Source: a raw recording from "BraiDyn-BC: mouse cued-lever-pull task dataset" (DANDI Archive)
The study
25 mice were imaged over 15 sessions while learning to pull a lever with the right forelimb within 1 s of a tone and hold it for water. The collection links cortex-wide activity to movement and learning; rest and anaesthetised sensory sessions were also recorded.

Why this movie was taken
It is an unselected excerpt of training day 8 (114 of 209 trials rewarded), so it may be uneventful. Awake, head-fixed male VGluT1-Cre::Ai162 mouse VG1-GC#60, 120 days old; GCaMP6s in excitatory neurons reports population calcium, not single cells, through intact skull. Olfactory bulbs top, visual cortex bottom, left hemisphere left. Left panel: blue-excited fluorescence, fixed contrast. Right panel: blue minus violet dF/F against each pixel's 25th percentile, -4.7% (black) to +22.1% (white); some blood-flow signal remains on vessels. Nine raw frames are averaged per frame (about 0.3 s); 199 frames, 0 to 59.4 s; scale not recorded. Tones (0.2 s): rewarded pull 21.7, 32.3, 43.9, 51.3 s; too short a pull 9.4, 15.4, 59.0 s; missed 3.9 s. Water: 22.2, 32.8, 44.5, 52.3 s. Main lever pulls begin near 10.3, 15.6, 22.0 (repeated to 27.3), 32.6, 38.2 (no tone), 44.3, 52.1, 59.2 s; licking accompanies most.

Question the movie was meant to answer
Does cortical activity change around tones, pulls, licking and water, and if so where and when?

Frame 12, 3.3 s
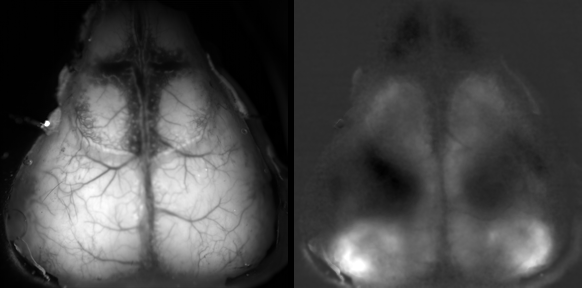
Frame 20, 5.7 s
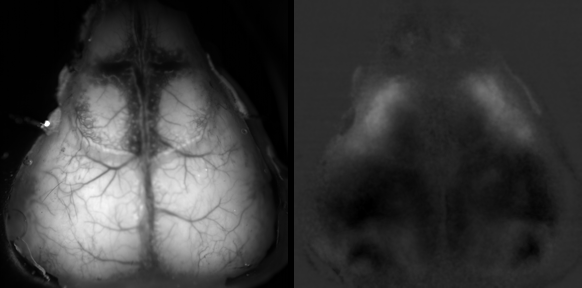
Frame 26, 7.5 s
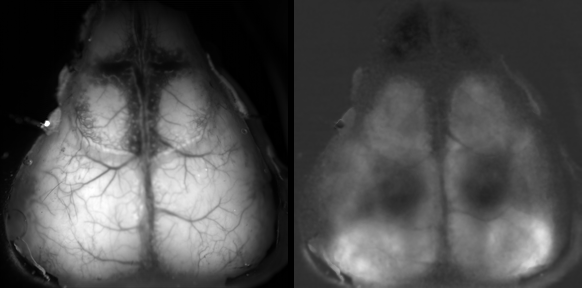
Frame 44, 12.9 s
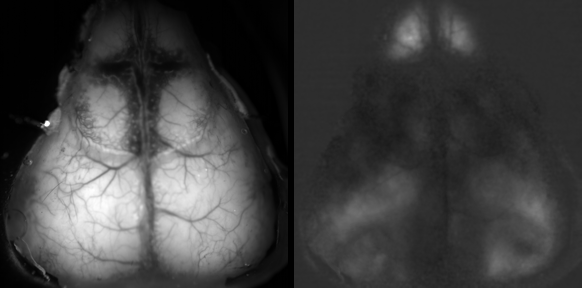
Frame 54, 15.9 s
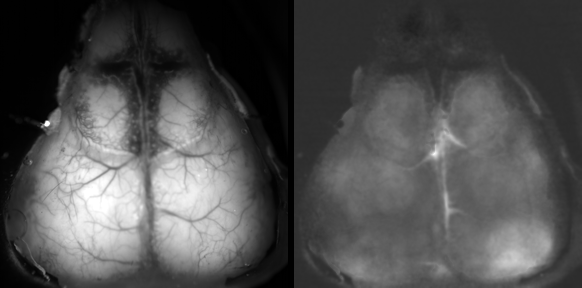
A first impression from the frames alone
Cortical state at the tone may predict how fast the mouse pulls, but not whether it is rewarded. Seen: the sheets or notes show a visual-high, medial-parietal-low pattern before the tones at 3.9 s (3.3 s frame), 9.4 s (8.4 s), 43.9 s (44.1 s, just after the tone) and 51.3 s (50.7 s, with strong frontal activity and only left visual cortex high). From the listed times, these tones gave a miss or the slower pulls, about 0.9, 0.4 and 0.8 s. The tones at 15.4, 21.7, 32.3 and 59.0 s came in other states (15.0, 21.1-21.9, 32.1 s, and 58.8 s in the notes), and pulls followed in about 0.2-0.3 s. Both groups include rewarded and failed pulls, so the link would be with readiness rather than success. Inference: the visual-high state may be disengaged or turned away from action, and somatosensory cortex may need to leave its low before a fast pull. Some fast pulls may already have been under way when the tone came. Licking began 0.2 s after the 51.3 s tone, so the delay there concerns the forelimb only. Eight trials sorted after the fact are a lead, not proof.

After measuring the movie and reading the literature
Brain pattern before tone tracked slower lever pulls
In one minute from one mouse, the four slowest of eight responses to a tone, including one miss, followed moments when visual cortex was brighter than the parietal-somatosensory region, but the link is no stronger than a choice made after looking can give and it did not repeat in another mouse.

The test that matters, all 209 tones with lever, load and pupil, could not be run, and the one other mouse with enough slow trials spoke against the claim. What follows concerns eight tones in one mouse.

A mouse waiting for a tone is not always in the same cortical state. Here the state just before the tone separates slow from fast responses: before 4 of 4 slow or missed tones visual minus medial-parietal signal was 5.8 to 14.1, before 4 of 4 fast ones -1.6 to -0.3. It holds across region sizes, positions, hemispheres and windows, and in blue-only fluorescence. Visual cortex carries most of it. The 51.3 s trial is a different, frontal and left-visual pattern, and the 43.9 s trial is slow only by the rounding step.

Its strength is modest. Without the miss the correlation is 0.58 (p 0.09), and the whole-cortex map reaches only p 0.06 (a smaller p in a check came from mishandled ties). Every shuffle of the latencies yields some pair of areas with as strong a link, so choosing areas after looking could produce it, as could excerpting one minute from thirty.

In rec_16131141, with five misses and four fast pulls, the relation was reversed (rho -0.56), and the single slow trial of rec_16130686 was ordinary. The same mouse on day 11 had only three tones, all fast.

What the contrast follows is body movement: it fell with load in 4 of 4 pulling movies, and the parietal region rose at 37 of 38 pulls. In this clip load before the tone tracked latency just as well. Against a pure stillness account, contrast and load were weakly linked across these tones and the partial correlation stayed 0.72; in the still mouse contrast did not follow load significantly. Cause is untested.

The idea that somatosensory cortex must first leave its low is contradicted by one pull, at 44.3 s, that began near the lowest parietal value; two others began after a partial rise.

I favour quiet waiting plus selection (65%), chance alone (18%), a real state in this mouse (12%), or eye-related drive (5%).

I found no such analysis in the dataset-paper passages read. The general idea is in print: pre-stimulus low-frequency power predicts reaction time and misses, engagement more than accuracy (PMC7758730), and a preprint links resting rotational phase at the cue to pulling (PMC13738511, abstract only). What would be new is only the slow visual-parietal contrast, and that is not established.

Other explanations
1) Chance alignment of slow fluctuations with eight tones alone (about 18%). For: random contrasts reach rho 0.72 easily, map p 0.06; autocorrelation 0.54 at 0.9 s. Against: clean 4 of 4 split, circular p 0.03.
2) Real readiness state in this mouse or session beyond stillness (about 12%). For: robust to ROI, window, hemisphere; partial on load 0.72. Against: opposite sign in rec_16131141, absent in rec_16130686; loses significance without the miss.
3) Eye, pupil or visual input raising visual cortex (about 5%). For: visual signal strongest; left and right visual differ at 51.3 s; source links visual traces to pupil around pulls. Not testable without eye video.
4) Blood-flow or display artefact (<1%). Against: blue-only agreement and little clipping.
5) Reader's idea that somatosensory cortex must leave its low before a fast pull. Against: the 44.3 s pull began from P = -3.8, near its lowest (1 of 3 high-contrast pulls). Not against: before the 10.3 and 52.1 s pulls P had partly risen to 3.8 and 2.9.
6) Time since last pull: no relation (rho 0.02).

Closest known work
Nearest opened: PMC7758730 (passages). Widefield imaging in mice; less pre-stimulus 3-6 Hz power goes with faster reactions and fewer misses, across cortex, strongest in somatosensory; mean baseline fluorescence slightly lower before Choice than Miss; engagement rather than accuracy. Same: pre-stimulus state against speed and engagement, not correctness. Differs: low-frequency power, wheel task, global. This movie (about 3.3 Hz) cannot measure 3-6 Hz. Left as new: only a slow visual-versus-parietal contrast as the marker, not established here.
PMC13738511 / PMC13746218 (opened, abstract only): mouse cortex-wide calcium; phase of a resting rotational mode at a randomly timed cue predicts whether the mouse pulls the lever. Very close in idea; whether it uses this dataset is not stated in the abstract. Differs: pull or no pull, rotational phase; abstract gives no latency.
PMC9671502 (opened, passages): widefield activity predicts self-initiated lever pulls seconds ahead, limb somatosensory most informative, visual least. Differs: no cue.
PMC6510533 (not opened, search abstract): ongoing bilateral fluctuations explain variability of evoked responses.

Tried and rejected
Repeated frames, clipping (1.3% of pixels at black), subtraction artefact: rejected. ROI size, window, lag, jitter and hemisphere: main result stable. Time since last pull and frontal activity: rho 0.02 and 0.19. Dropping single or paired trials: leave-one-out rho 0.58-0.77, not significant without the miss. Positive controls: P rose at 37 of 38 pulls, visual ROIs rose 2.7-3.5% at both flashes in the anaesthetised movie of the same mouse.
Projection and excerpting: each clip is 60 s of a 30 min session and 8 of 209 tones, so excerpting could have produced the link. Nine-frame averaging blurs onset by 0.3 s, but tone-free frames were used and a one-frame lag keeps the result. The 25th-percentile baseline adds a constant per pixel, nearly, so it should not reorder trials (inference); it does make values incomparable between mice. Slow indicator decay can carry earlier activity into the pre-tone frames (established knowledge). ROIs in other mice were placed by eye. Full sessions and pupil data were not reachable.

